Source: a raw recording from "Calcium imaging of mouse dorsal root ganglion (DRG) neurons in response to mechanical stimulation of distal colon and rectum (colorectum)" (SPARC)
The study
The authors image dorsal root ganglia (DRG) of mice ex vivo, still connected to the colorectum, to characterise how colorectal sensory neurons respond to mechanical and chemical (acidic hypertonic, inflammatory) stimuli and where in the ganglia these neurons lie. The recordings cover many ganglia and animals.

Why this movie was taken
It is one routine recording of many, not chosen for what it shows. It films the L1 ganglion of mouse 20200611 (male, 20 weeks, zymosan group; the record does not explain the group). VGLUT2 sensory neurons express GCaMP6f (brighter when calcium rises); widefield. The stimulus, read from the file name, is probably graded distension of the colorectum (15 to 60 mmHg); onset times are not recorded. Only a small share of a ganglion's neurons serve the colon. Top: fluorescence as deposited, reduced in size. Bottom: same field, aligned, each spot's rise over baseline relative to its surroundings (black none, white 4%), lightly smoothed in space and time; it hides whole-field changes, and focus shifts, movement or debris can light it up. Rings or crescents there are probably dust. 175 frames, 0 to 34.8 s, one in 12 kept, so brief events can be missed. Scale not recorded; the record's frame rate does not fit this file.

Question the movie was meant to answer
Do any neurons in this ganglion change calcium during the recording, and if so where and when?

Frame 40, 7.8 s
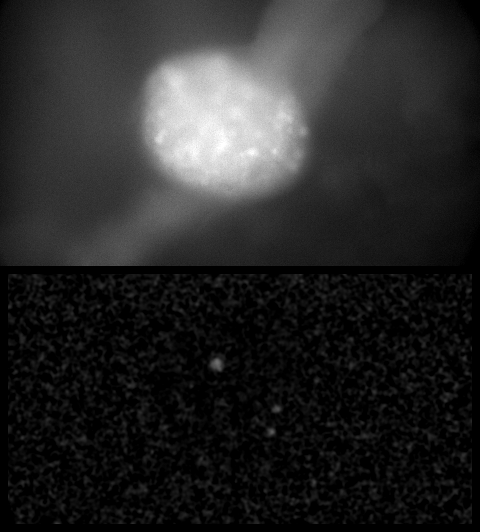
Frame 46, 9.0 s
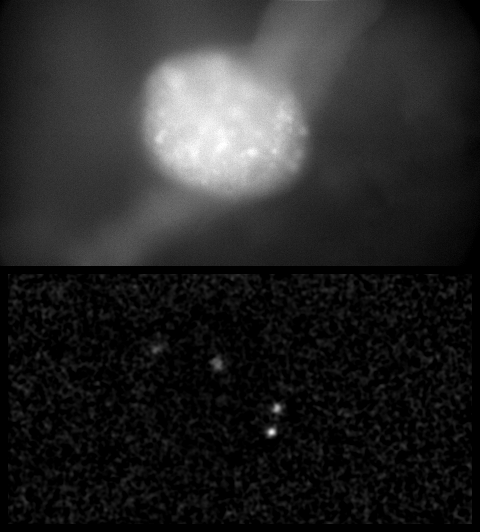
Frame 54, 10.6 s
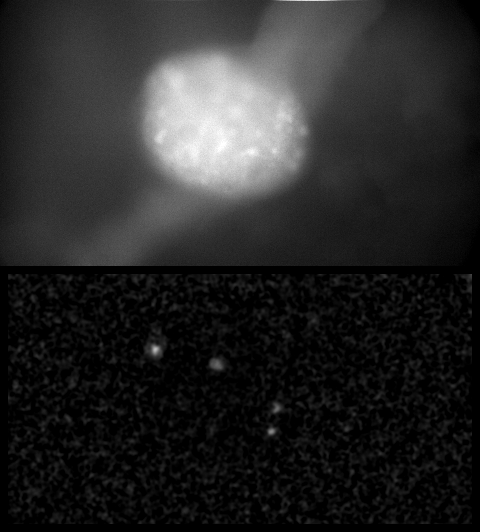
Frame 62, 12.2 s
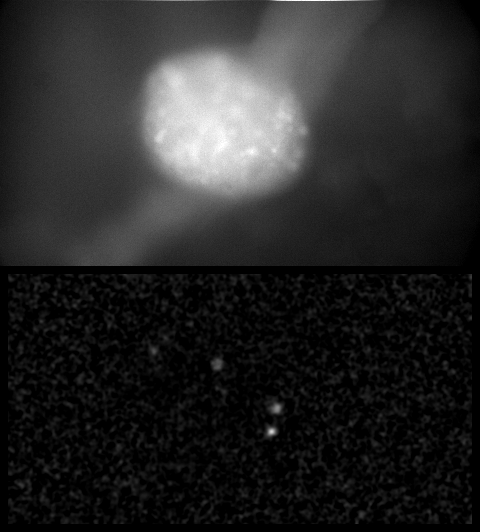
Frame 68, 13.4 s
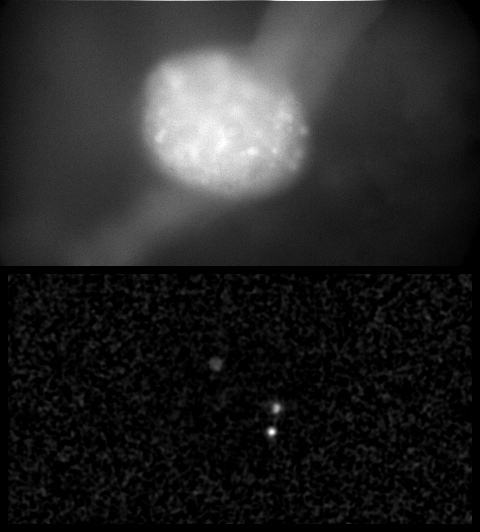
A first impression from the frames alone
Two separated neurons show two calcium bouts in lockstep, the second slightly larger. Seen: both spots are absent at 6.8 s, present at 7.8 s, strong at 8.8-9.8 s, reduced together at 10.6-11.8 s, strong again at 12.8-13.4 s, then fade together. They keep the same rank and show no visible lag, and dark tissue lies between them. Known: spikes raise somatic calcium, and DRG somata are normally independent, with more coupling reported after inflammation. Inference: one input drives both (a gut-wall contraction, or overlapping receptive fields), or they are electrically coupled. A third possibility the notes did not consider is that the two spots belong to one neuron, for example its soma and a coiled or superficial stretch of its stem axon, which would give zero lag without coupling. The larger second bout argues against desensitisation over this pause, although leftover calcium contributes. The 12-fold frame skipping limits how tight the synchrony can be said to be.

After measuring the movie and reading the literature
Two separated ganglion spots rise and fall together
In one mouse sensory ganglion serving the gut, two cell-sized spots three to four spot-widths apart brightened and dimmed together in six of six episodes seen across four recordings, but whether they are two neurons, and what links them, is untested.

No test available here separates shared input, coupling and a single cell: that needs full-rate files, proof of two somata and a gap-junction blocker. What follows is one pair in one ganglion of one mouse.

Sensory neurons in a dorsal root ganglion make no synapses with each other and normally report their own patch of tissue. Here two cell-sized spots in an L1 ganglion still attached to the colorectum rise and fall together.

The observation holds. Both brighten in the deposited fluorescence from about 7.6 s, dip together near 11.6 s, peak again at 13 s and fade by about 18 s. The second peak is higher in both (5.4 against 4.8%, 4.2 against 3.4%), but starts from leftover signal, so it says little about desensitisation. Tissue between them stays dark. Any lag is below the 0.2 s frame step. One trace is nearly a scaled copy of the other: the leftover is 1.2 times noise, and a one-frame shift worsens it.

Across all four movies of this ganglion, six of six episodes are joint, with no clear solo bout; brief threshold mismatches sit at episode edges. Zero of nine other-cell traces follow the pair. The match is strict in only two movies (r 0.971, 0.982), both above every one of 45 L6 pairs (maximum 0.857). In the two blurred movies r is 0.876 and 0.795, the latter below that maximum. Whole-trace fast correlation exceeds passive tissue in only one of four.

An optical ghost is unlikely and motion is small. Frame skipping and light smoothing cannot make two spots, but hide spike-level lag; a B-only event of 0.5% would have been missed.

The cause is inferred. Overlapping endings in one patch of gut wall is simplest (about 40%). Coupling within the ganglion follows (about 33%): the pairing is stable across stimuli, bout times differ between the distension files, and the nearest paper I opened reports neuron-neuron dye coupling rising from 0.7 to 12.1% after colitis (PMC4602093). Against it, the spots are three to four widths apart. One neuron seen as soma plus coiled axon (about 20%) fits the timing, less well the two round spots.

The record and the group's paper do not discuss synchronous pairs, and this 20-week mouse lies outside the paper's stated ages. Two key papers on joint firing could not be opened. What is new is only this repeated joint activity of one separated pair; I class it as a new case of a known kind.

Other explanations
1. Electrical or glia-mediated coupling within the ganglion, about 33%. For: no detectable lag in the sharp movies, same partner in four recordings of two stimulus types, no clear solo bout. A review reports neuron-neuron coupling in 12.1% of neurons after DNBS colitis against 0.7% in controls (PMC4602093); this mouse is in the zymosan group, a different agent. Against: the spots are three to four widths apart with dark tissue between; another paper saw no neuron-to-neuron dye coupling at any age (PMC9916822); whole-trace fast correlation is mostly unremarkable. Test needed: blocker; not possible here.
2. One neuron seen twice (soma plus coiled or shallow stem axon), about 20%. For: identical timing is automatic. Against: both spots are round, soma-sized, of comparable dF/F and well apart, with no linking fibre in the activity maps. Test needed: dye or stack; not excluded.
3. Chance similarity of independent neurons, about 4%. For: processed-panel r reaches 0.95 among L6 candidates under a shared stimulus. Against: six of six episodes joint; 0 of 44 L6 pairs over 15 px apart reach r 0.9.
4. Optical ghost, motion or focus artefact, about 3%. Against: of four other active-cell events, three show no copy at either pair offset and one a weak value (0.46 against 2.81); static autocorrelation at the offset is 0.03-0.07, within the ring range, against 0.40 for a synthetic 70% ghost. Shifts are small.

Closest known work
Nearest opened: PMC4602093, review of satellite glia in gut pain; neuron-neuron dye coupling rises after DNBS colitis (12.1% against 0.7%). Same: gut inflammation, mouse DRG. Differs: dye passage, not joint activity. Left as new here: only the repeated joint calcium episodes of one separated pair in a gut-connected ganglion; not the idea of coupling.
Kim 2016, PMC5017920 (tried, not in the open collection): known only through citing text, e.g. PMC9916822, which says in vivo calcium imaging revealed neuron-neuron interactions mediated by gap junctions. Probably closest in kind; details unchecked.
PMC12140901 (opened): clustered firing of adjacent DRG neurons after nerve injury, none in uninjured DRG. Same: joint firing. Differs: larger sporadic clusters, nerve injury.
Zheng 2022, PMC8776619 (tried, not available).
PMC9916822 (opened): no neuron-to-neuron dye coupling in ageing mice.
PMC3791392 (opened): synchronous transients along single colonic afferent endings. Same: one neuron can show several synchronous spots. Differs: in gut wall, varicosities.
PMC6513768 (opened by word search): same group, L5-S1 colorectal neurons; the passages returned report no synchronous pair.
PMC11024818 (opened by word search): glial calcium signals, not neuron pairs.

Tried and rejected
Ghost image: unlikely from other-cell offsets and static autocorrelation, with a synthetic ghost as positive control. Motion or focus: shifts small, annulus changes little. Processing: the spots and joint time course are in the deposited panel; the bottom panel's smoothing in time would raise r, so ratios and shifts were measured on the top panel. Those traces were themselves lightly smoothed, and only one frame in 12 is kept, which cannot create two spots or repeated joint bouts but can hide a lag or unshared spikes. No projection was used. Lyr1 and Lyr2 as one trial at two depths: rejected, because the pair and a third cell fire at different times and frame-to-frame motion is barely correlated. Decay difference: not established. Whole-trace fast correlation as proof of spike-level coupling: rejected, 3 of 4 recordings lie within the passive range. Five searches for coupling or synchrony and three for colonic afferent recordings found no report of this pair.

